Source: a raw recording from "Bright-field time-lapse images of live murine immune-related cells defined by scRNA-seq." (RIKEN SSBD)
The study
The depositors filmed single live mouse cells in bright field, then isolated each with an automated cell picker and assigned its type by single-cell RNA sequencing. One set covers three cell lines (T cell, leukemia, hematopoietic progenitor); the other covers primary peripheral blood mononuclear cells (CD4+ T, CD8+ T and B cells).

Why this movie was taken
It is one of many recordings pairing a live cell's appearance with its sequenced type, and was not chosen for any event. It shows one primary blood B cell; any other cell in view is of unknown type. No treatment, stimulus or control is recorded; medium, temperature and substrate are unknown. Greyscale transmitted light, Nikon Ti2-E, 20x objective, one focal plane; no reporter, so brightness is optical contrast and depends on focus. 30 frames, 1 min apart, 0 to 29 min. The field is a 32 x 32 µm crop, enlarged 4x to 0.08 µm per pixel, with fixed contrast and no averaging or dropped frames. The crop appears re-centred on the cell in each frame (inferred), so travel across the dish cannot be read and background objects may shift.

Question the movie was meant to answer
Over 29 min, do this B cell's outline, size, orientation or internal texture change, and if so when and how?

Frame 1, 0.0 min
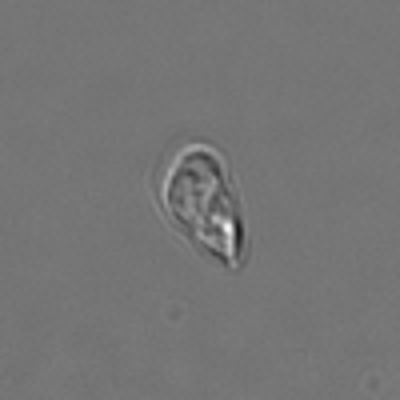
This primary mouse blood B cell is already polarized, in the hand-mirror shape that crawling lymphocytes adopt, rather than the sphere expected of a resting one. It is about 10 µm long and 5 µm across at its broad end. A smooth, rounded body tapers to a narrow, pointed end that has the strongest contrast, so that end is probably thicker or sits at a different height.

A small B cell is mostly nucleus, wrapped in a thin layer of cytoplasm and an actin cortex. In migrating lymphocytes generally, actin polymerization pushes the front out, while myosin II squeezes the rear into a uropod, where the centrosome and many organelles gather behind the nucleus. By that pattern, the broad end here would be the front, with the mottled texture inside it probably the nucleus, and the point would be the uropod. One frame cannot confirm this: the cell could also be tethered at its tip, or deformed by handling.

The membrane outline is continuous, with no blebs or swelling, so nothing suggests a dying cell. No stimulus is recorded, so the movie tests whether this polarity is maintained, reoriented or lost over 29 min. Because the view stays centred on the cell, its travel can be read only from background marks moving past it.

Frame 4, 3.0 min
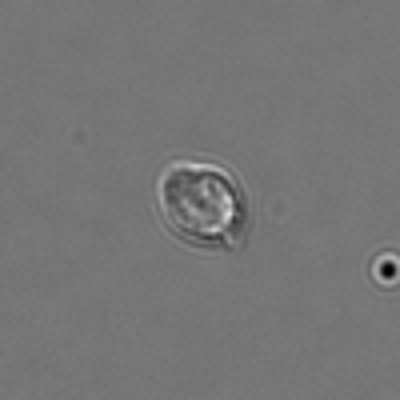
The B cell loses its hand-mirror polarity and rounds up within two minutes, yet keeps travelling. By 1 min it has shortened, its broad end has widened and flattened, and its point has frayed into two short tips. By 2 min it is nearly round, about 6.5 µm across, and by 3 min it is slightly oval with a stub about 1 µm long.

This speed fits remodelling of the cortex without growth or swelling: protrusion and adhesion probably weakened while cortical tension pulled the cell toward a sphere. A rounder, thicker cell also explains the stronger rim contrast. The stub could be a uropod remnant, a retraction fibre or a new protrusion; its absence at 2 min favours re-extension, though it may have been out of focus.

Two faint specks pass the cell together, 4–8 µm each minute, keeping their spacing to within about 0.3 µm. Free specks would diffuse apart, so they are probably stuck to the dish, and the cell itself covers about 16 µm in three minutes, roughly toward its former point. That weakens my uropod assignment: the point may have been a leading protrusion, unless flow is rolling the cell along. No blebbing suggests death.

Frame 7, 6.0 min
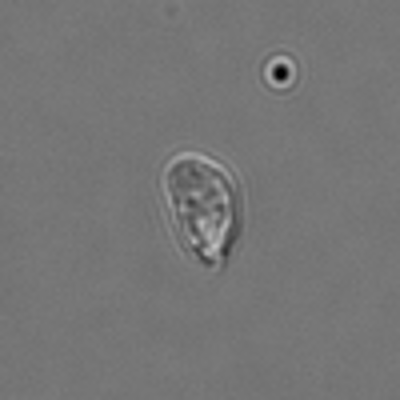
The B cell breaks symmetry again, cycling from nearly round back to a hand-mirror shape, so its earlier rounding was reversible. At 4 min it is a compact oval, about 7.5 by 5.5 µm, with no clear stub. By 5 min it has a slender tail about 3 µm long, and by 6 min the tail is gone and the body itself tapers, about 9 µm long. The cell probably pulled the tail in, or cytoplasm flowed into it as the cortex was remodelled. Absence at 4 min followed by a longer tail favours regrowth over a lasting uropod remnant.

Three background specks move together past the cell by 5–8 µm each minute without changing their spacing, so they are probably fixed to the dish and the cell travels over it, roughly toward its narrow end. That argues against flow carrying specks past an anchored cell. The speed is plausible for crawling, as naive mouse B cells average about 8 µm/min in lymph node follicles [PMC9627044]. Moving narrow end first would be unusual for a uropod, so this end is probably a leading protrusion. Motion that continues even while the cell is rounded keeps passive rolling or drift possible.

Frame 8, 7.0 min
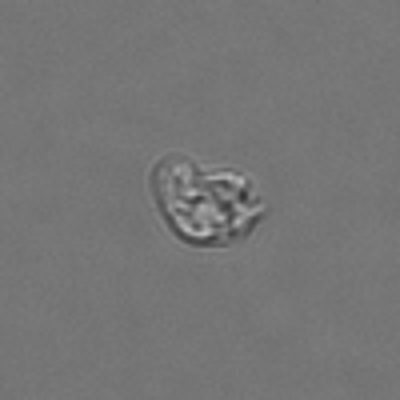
The B cell reorganizes its cortex again within a minute, replacing the smooth hand-mirror with a bent, two-lobed shape about 9 µm long and 7–8 µm across. Beside the main body it now carries a rounded lobe about 3 µm wide, set off by a sharp notch. Opposite, it narrows to a frayed end with fine tips, about a quarter turn from the taper at 6 min.

The change does not interrupt its travel: the cell covers nearly 10 µm on much the same heading as before, measured against faint background texture. That puts the lobe on the trailing side and the frayed end about 60° off the heading. The lobe could be a pseudopod, a large bleb where pressure lifted membrane from a weakened cortex, or part of the cell body left behind as the rest moves on; texture reaching into it shows it already holds more than clear fluid. The notch suggests locally contracted or anchored cortex, and the tips could be small protrusions, ruffles or retraction fibres. The cell could instead have rolled, and the rim's switch from light to dark indicates a height or focus change, so its larger outline does not prove spreading or growth.

The cell's axis is therefore unstable while its heading is not.

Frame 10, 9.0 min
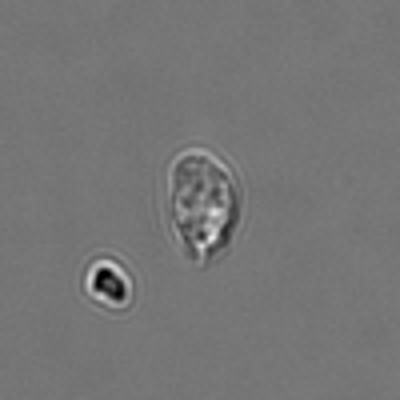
The B cell resolves its bent, two-lobed shape into a single axis, re-forming the hand-mirror within two minutes. By 8 min the side lobe and notch are gone, and the narrow end, about a quarter turn from its 7 min position, carries a blunt tail about 2.5 µm long beside a finer tip. By 9 min one slender tail remains, about 1.5 µm long, on a smooth body about 5.5 µm wide. The cell probably reabsorbed the lobe, which fits either a pseudopod or a bleb, as actomyosin tension drew the cortex into one taper; rolling may have added to the turn.

A compact object about 3 µm across, perhaps a platelet or debris, shifts about 8 µm from the tail side between 8 and 9 min, without touching. Faint background texture shifts equally, and by about 8 µm in the minute before, so the cell is moving over the dish roughly toward its narrow end. This repeats the earlier motion and argues against a cell tethered by its tail while flow carries the object past. A tail that points ahead fits a leading protrusion better than a uropod, although passive transport would not require either.

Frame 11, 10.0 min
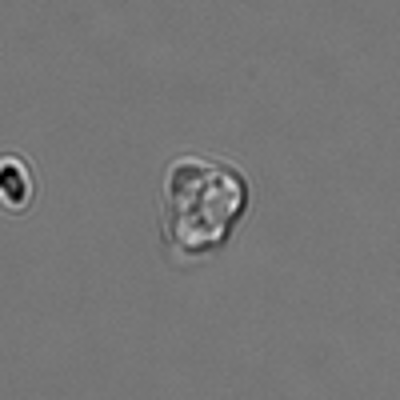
The B cell drops its single-taper shape again within a minute. It draws in the slender tail, shortens from about 9 to 7.5 µm, and bulges along the flank facing away from the compact object. Shallow indentations set this broad lobe off from the rest of the body. As at 7 min, texture fills the lobe, favouring a pseudopod or displaced cell body over a clear bleb. Actin-driven protrusion there, with contraction at the old tail, would explain both changes, though rolling could also rearrange the outline. A faint veil near the former tail may be a thin, out-of-focus membrane remnant.

The object shifts about 11 µm relative to the cell, and the faint background texture shifts with it, so the cell moves obliquely between the old tail and the new bulge. The object keeps its tilt rather than tumbling, as expected of something settled on the dish. The new bulge therefore lies on the forward side, which supports a pseudopod there. Losing the tail without interrupting the motion shows that the slender tail is neither an anchor nor necessary for travel.

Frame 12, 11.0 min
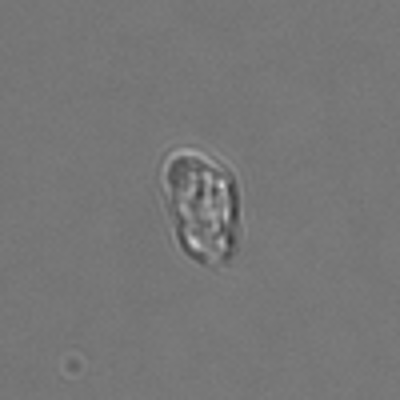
The B cell re-elongates within a minute, drawing in the flank lobe and stretching from about 7.5 to 9 µm while narrowing to about 5 µm. Lengthening as it narrows fits redistribution of existing volume: cortical contraction along the flanks probably squeezed cytoplasm lengthwise, perhaps helped by actin-driven extension at the ends. The interior has changed too, with its mottling drawn into streaks along the new axis, so the contents, probably including the deformable nucleus, were reshaped with the cortex.

A smooth, texture-poor cap, already present at 10 min opposite the faint veil, is now larger and rounder. In crawling lymphocytes generally, an actin-rich front excludes organelles, so its texture alone would suggest a leading edge. The compact object has left view, but faint background texture shows that the cell moves about 10 µm toward its narrower end, leaving the cap at the rear. The cap is therefore more likely trailing cortex or membrane with few organelles, or a raised, tilted end, which would also explain why its rim differs from the rest of the outline.

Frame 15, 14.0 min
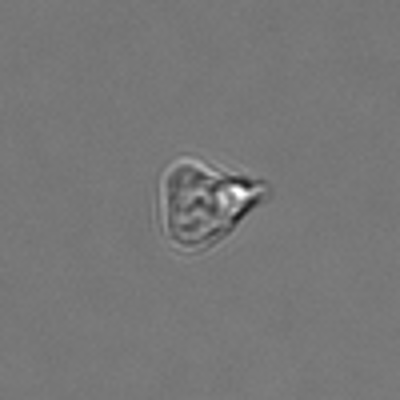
The B cell runs another full cycle of losing and rebuilding its axis while it keeps travelling. By 12 min it rounds to about 6.5 µm; by 13 min it stretches to about 9.5 µm with a two-pronged end, and by 14 min that end is a single sharp point, turned by roughly 50–60°. The cell moves about 4, 15 and 9 µm in these three minutes on one steady heading, so even the rounded state does not stop it, and the prongs lie on its forward side. They are probably two short protrusions, of which one was withdrawn or merged before 14 min; cortex pulled in between two adhesions could also make the concave edge.

The broad, smooth side re-forms facing much the same way as the 11 min cap, and again trails, so polarity may have some memory. At 14 min mottling, probably including the nucleus, fills this side, while the high-contrast point is set apart. Contrast alone would suggest a contracted, thicker uropod, but the point lies forward of the body, some 65° off the heading, so a protrusion being re-aimed fits better.

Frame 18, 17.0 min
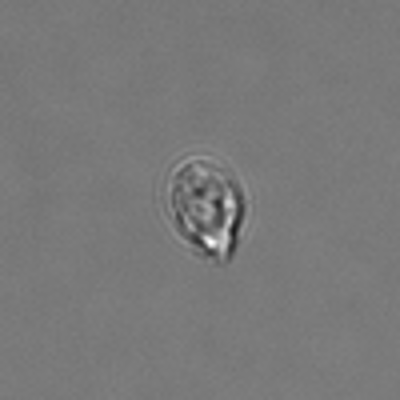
The B cell now keeps its polarity while turning it, instead of rounding up and starting over. In every frame from 14 to 17 min it has one broad and one narrow end. The narrow end swings about 50° by 15 min and nearly as far again by 16 min, then settles close to that heading, so a single axis can last several minutes.

The cell stretches to about 10 by 5 µm at 15 min, its broad end faint and probably thin. By 16 min that end is wider and indented, with a blunter, lower-contrast tail, and by 17 min it is a smooth oval about 8.5 by 6 µm. Throughout, the cell travels about 7–13 µm each minute in nearly the direction it held before, and the swing brings the narrow end into line with that path. This fits steering of a narrow leading protrusion, with the broad, nucleus-filled body following. The changing outline argues against rigid rotation alone, but rolling could contribute, and a body carried passively could also swing into line.

A compact spot near the tail at 15 min may be an organelle cluster, or light focused by a thick region.

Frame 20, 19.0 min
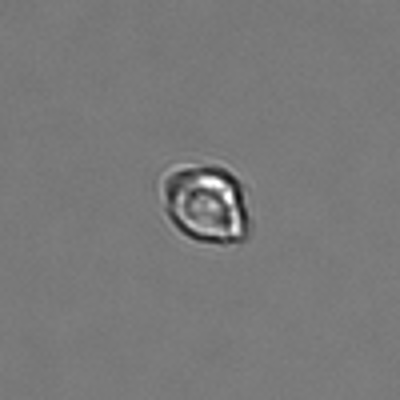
The B cell makes another stretch-and-contract cycle, and this time its travel stops. By 18 min it lengthens from about 8.5 to 10 µm and narrows to about 5 µm, still moving about 7 µm on its old heading. Its tail swings 55–60°, out of line with that path. A rounded lobe about 3 µm wide bulges from one side of the broad, trailing end, bounded by a concave flank. Texture reaches into the lobe, so it probably holds displaced cell contents rather than being a clear bleb.

By 19 min the cell has moved only about half a micrometre. The lobe is absorbed and the cell is about 8 by 6 µm, its tail reduced to a blunt corner turned partly back. Earlier roundings did not halt it, so this is a different state: protrusion probably failed, or a firmer contact held the cell while its cortex contracted. Shortening and thickening would explain the stronger rim, though a height or focus change contributes. The ringed centre could be the nucleus, but may be an optical fringe following the outline.

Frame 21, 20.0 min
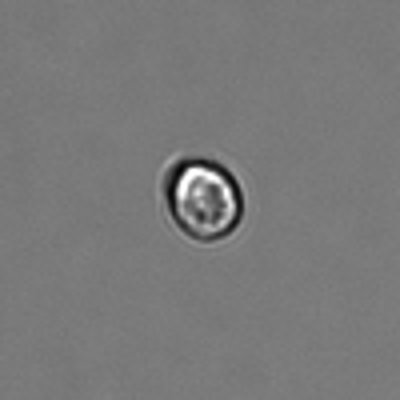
The B cell ends its run of sustained polarity and rounds up in place, drawing the last blunt corner of its tail into a smooth oval about 7 by 6 µm. It had kept a recognizable narrow end from 14 to 19 min, so polarity can last several minutes but is still not stable. The tail had already shortened by 19 min, so this looks like the end of the same contraction. Cortical tension probably pulled the cell toward a sphere as protrusion weakened, and a thicker profile would explain the darker, more continuous rim.

Against the background texture the cell has stopped advancing and shifts nearly 3 µm back along its former path, perhaps recoiling toward a remaining contact as the tail is drawn in.

The smooth inner ring of 19 min gives way to several dark patches under 1 µm across. These could be chromatin clumps, known in small lymphocytes, or organelles, but a focus change could reveal them too. That weakens my reading of the ring as the nuclear edge. The smooth outline, without blebs or swelling, fits the earlier reversible roundings.

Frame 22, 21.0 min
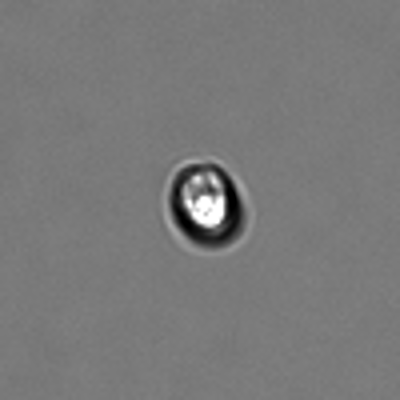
The B cell stays rounded for a second minute, an oval about 7 by 6 µm with no new tail or lobe, so the biological change here is probably in its height or tilt more than its polarity. Its rim broadens, and light concentrates into an off-centre patch, as expected if a more nearly spherical cell acts as a stronger lens or sits farther from the focal plane. Continued cortical tension could thicken the cell and lift one side.

The heaviest part of the rim is now on nearly the opposite side from 20 min, which suggests tilting or rolling rather than uniform rounding. The cell also shifts about 2.5 µm forward again, which leaves it within about 1 µm of its 18 min place. Rocking without net travel fits a cell pivoting on a lasting contact. A focus shift alone could change much of the contrast, and no background object is present to test it.

The dark patches are mostly lost in the saturated centre, so their disappearance says nothing about chromatin or organelles. A shallow dimple at one end may be locally contracted cortex. The outline barely enlarges and shows no blebs, giving no clear sign of swelling or death.

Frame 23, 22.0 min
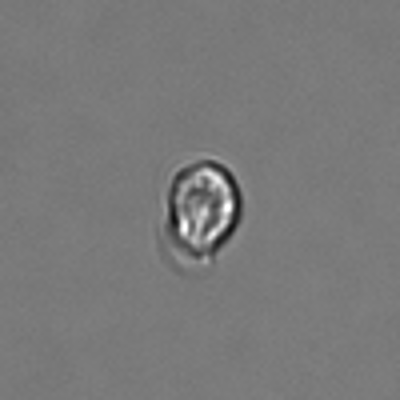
The B cell breaks symmetry again after two minutes of rounding, drawing one end into a short taper, so this rounding was reversible too. It lengthens from about 7 to 8 µm and narrows slightly, and the new point, tipped by a tiny nub, forms opposite the 21 min dimple. Beside the point, a faint, texture-free crescent extends 1–1.5 µm beyond the main rim. It may be a thin, actin-rich lamella spreading on the substrate, which would make this end a candidate front, or membrane left behind as the tail contracts, like the veil at 10 min. An optical fringe from a tilted edge is also possible.

The rim thins and the saturated centre resolves into mottling, with a pale streak running toward the point. The cell has probably flattened or settled back toward focus, so the 21 min glare was mainly a lens or height effect, not lost internal structure. The streak suggests contents being drawn along the new axis. There are still no clear signs of death.

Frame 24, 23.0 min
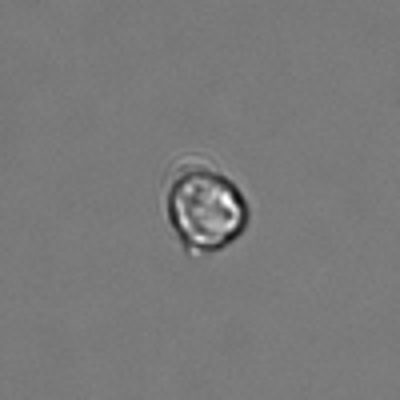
The B cell loses the taper it had just formed and rounds up to about 6.5 µm across, so this attempt at polarity lasted roughly a minute. Cortical tension probably drew the point back into the body, but a short spur and tiny nub remain where it was, turned by only about 20°, perhaps a uropod remnant or a still-attached retraction fibre.

The faint, texture-free crescent beside the point is gone, and a similar one, extending about 1.5 µm, now lies almost opposite the nub. Because nub and crescent did not turn together, rigid rotation cannot explain this. The cell may have withdrawn one thin, actin-rich lamella and extended another, or membrane may be lifting off the cortex at changing sites. Which side leads cannot be told from travel, because the cell has moved less than 1 µm in each of the last two minutes; the new crescent faces away from the heading it held before it stopped. The crescent's concentric lines leave a tilt-related optical fringe possible.

The pale internal streak has given way to scattered patches, as expected if the contents relaxed with the outline.

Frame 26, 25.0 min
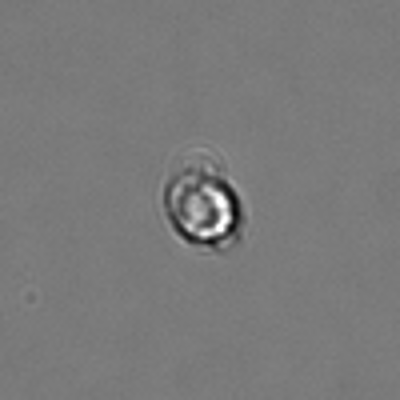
The B cell ends its pause and starts to travel again while holding a nearly round body with a protrusion on one side. It moves less than 1 µm by 24 min, then about 10 µm by 25 min, back on its old heading and away from the faint crescent. The crescent stays on almost the same flank for three minutes and grows from about 1.5 to 2 µm as a smooth dome. Beneath it, the main rim becomes broken by 24 min and remains so at 25 min. An actin-driven lamella would explain a thin extension, but a lamella at the front should lead. Because the dome trails, a bleb or membrane left behind as the body pulls forward now fits at least as well; repeated blebs could be missed between frames.

The former nub vanishes by 24 min, and a new spur forms about 40–65° away, becoming clearer at 25 min. It lies on the forward side, so it is probably a new protrusion or contact rather than a trailing fibre.

Mottling gives way to a ringed centre only about 3 µm across, small for a B-cell nucleus, so an optical fringe is likelier.

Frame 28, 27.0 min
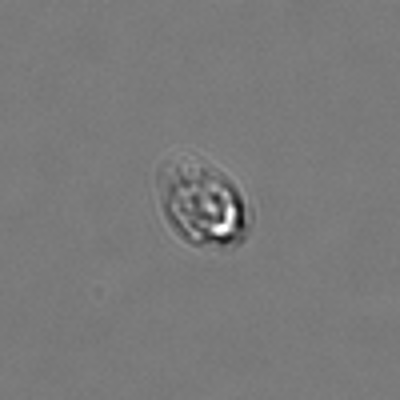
The B cell turns its one-sided protrusion into a whole-cell axis, stretching from a nearly round body with a dome to a continuous oval about 8.5 by 6 µm. At 26 min the dome is fainter, slightly smaller and turned about 15–20°, while the spur opposite has gone. By 27 min the boundary between dome and body is mostly lost and fine texture reaches into the broad, low-contrast end. Cytoplasm has probably flowed into the protrusion, or the body has stretched into it, which argues against a persistent clear bleb.

The cell keeps travelling away from the dome, about 6 µm by 26 min and 10 µm by 27 min, measured against background texture. The speck seen at 25 and 26 min has left view by then, and the one at 27 min is another. The broad, low-contrast end therefore trails, and the end with the heavy rim and strong highlight faces forward. That end is probably the thicker one, perhaps with contraction or a new contact there, although tilt could contribute. The dome is unlikely to be the front.

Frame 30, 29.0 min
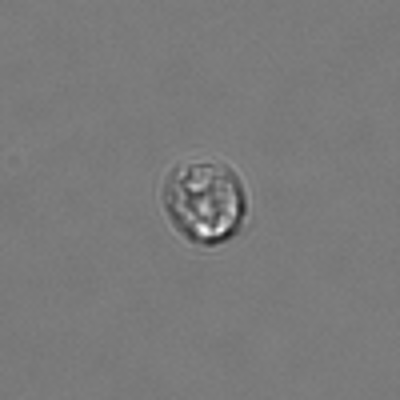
The B cell rounds up once more while still travelling. It first loses the contrast between its two ends, becoming an evenly rimmed oval about 8.5 by 6 µm at 28 min, turned roughly 30°, then shortens to about 7 by 6.5 µm by 29 min. The cell probably drew its trailing extension into a levelled body before cortical tension shortened it. The heavy rim then returns on broadly its former side, which again faces the heading, suggesting some remembered polarity or renewed tilt.

The faint speck and the background texture both shift about 7 and then 5.5 µm along one straight heading, so the cell keeps moving away from the former dome. Agreement between the two excludes free diffusion of the speck.

Over 29 min the outline and axis change almost every minute, with repeated reversible roundings but no clear growth or death. Yet the cell covers about 180 µm on nearly one heading, stopping only from 18 to 24 min. Its narrow or heavy-rimmed end usually faces forward. The cell is alive and remodelling its cortex; whether that remodelling drives the travel, or flow carries a loosely attached cell, remains unresolved.

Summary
This blood B cell reshapes itself almost every minute while travelling steadily across the dish. In lymphocytes generally, actin polymerization extends one side while myosin II tenses the cortex and narrows another. No molecule is labelled here, so that mechanism is inferred. The cell starts as a 10 by 5 µm hand-mirror, rounds by 2 min and re-polarizes by 6 min. It forms a textured side lobe at 7 min, resolves it into one tail by 9 min, and bulges again at 10 min. After stretching at 11 min and rounding at 12 min, it keeps a narrow end from 14 to 19 min while repeatedly redirecting it. Until 18 min it moves about 4–15 µm each minute on nearly one heading. It then stops for six minutes, rounding at 20–21 min and briefly tapering at 22 min. From 23 min it carries a smooth dome. By 25 min it is travelling again, with the dome trailing, and the dome merges into a broad end by 27 min. It rounds again by 29 min. Net travel is about 180 µm. Each earlier rounding reversed, so rounding looks like part of normal remodelling, and most roundings did not interrupt travel. Active crawling is plausible but not proven.

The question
The movie answers this partly: clearly for outline and orientation, less so for size and texture. Outline changes almost every minute, between elongated (0, 6, 9, 15, 18 min) and nearly round (2, 12, 20–21, 23, 29 min) shapes. Orientation swings by about 50° within a minute around 14–18 min, although rolling may contribute. Length ranges from about 6.5 to 10 µm, but width usually changes the opposite way, so there is no clear net growth; volume cannot be measured. Texture changes too, from mottled (9 min) to streaked (11, 22 min) and patchy (20, 29 min), but focus and cell height confound this, especially at 21 min. The cause of these changes cannot be read.

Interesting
1. The heading is far steadier than the shape. Background specks keep their spacing as they pass, so they are fixed and the cell moves: about 8 µm/min outside the pause, like naive B cells in follicles [PMC9627044]. A rounded B cell from another plate stayed put, so travel is not a general artefact. However, two other cells from the same plate headed within about 30° of this one, so flow, tilt or a gradient may bias them all. Confidence is high for travel, low to moderate for active crawling. Test: film dead cells or beads beside live cells, with myosin or Arp2/3 inhibition.

2. The narrow, high-contrast end usually faces forward, unlike a classical uropod. A CD8+ T cell from another plate instead trails a dark bulb and turns with it. The heavy rim faces the heading in most travelling frames and loses that side at 19–22 min, during the pause. Uneven lighting is unlikely, since another cell from this plate is dark on a different flank. Confidence is moderate for the geometry, low for the mechanism. Test: an actin reporter with a uropod marker, imaged in 3D.

3. The smooth dome appears while the cell is parked, then trails when it moves off, and gains texture by 27 min. It could be a misdirected lamella, repeated blebs, or membrane left behind. Confidence is moderate that it is a real protrusion, low on its type. Test: image actin and membrane every few seconds.

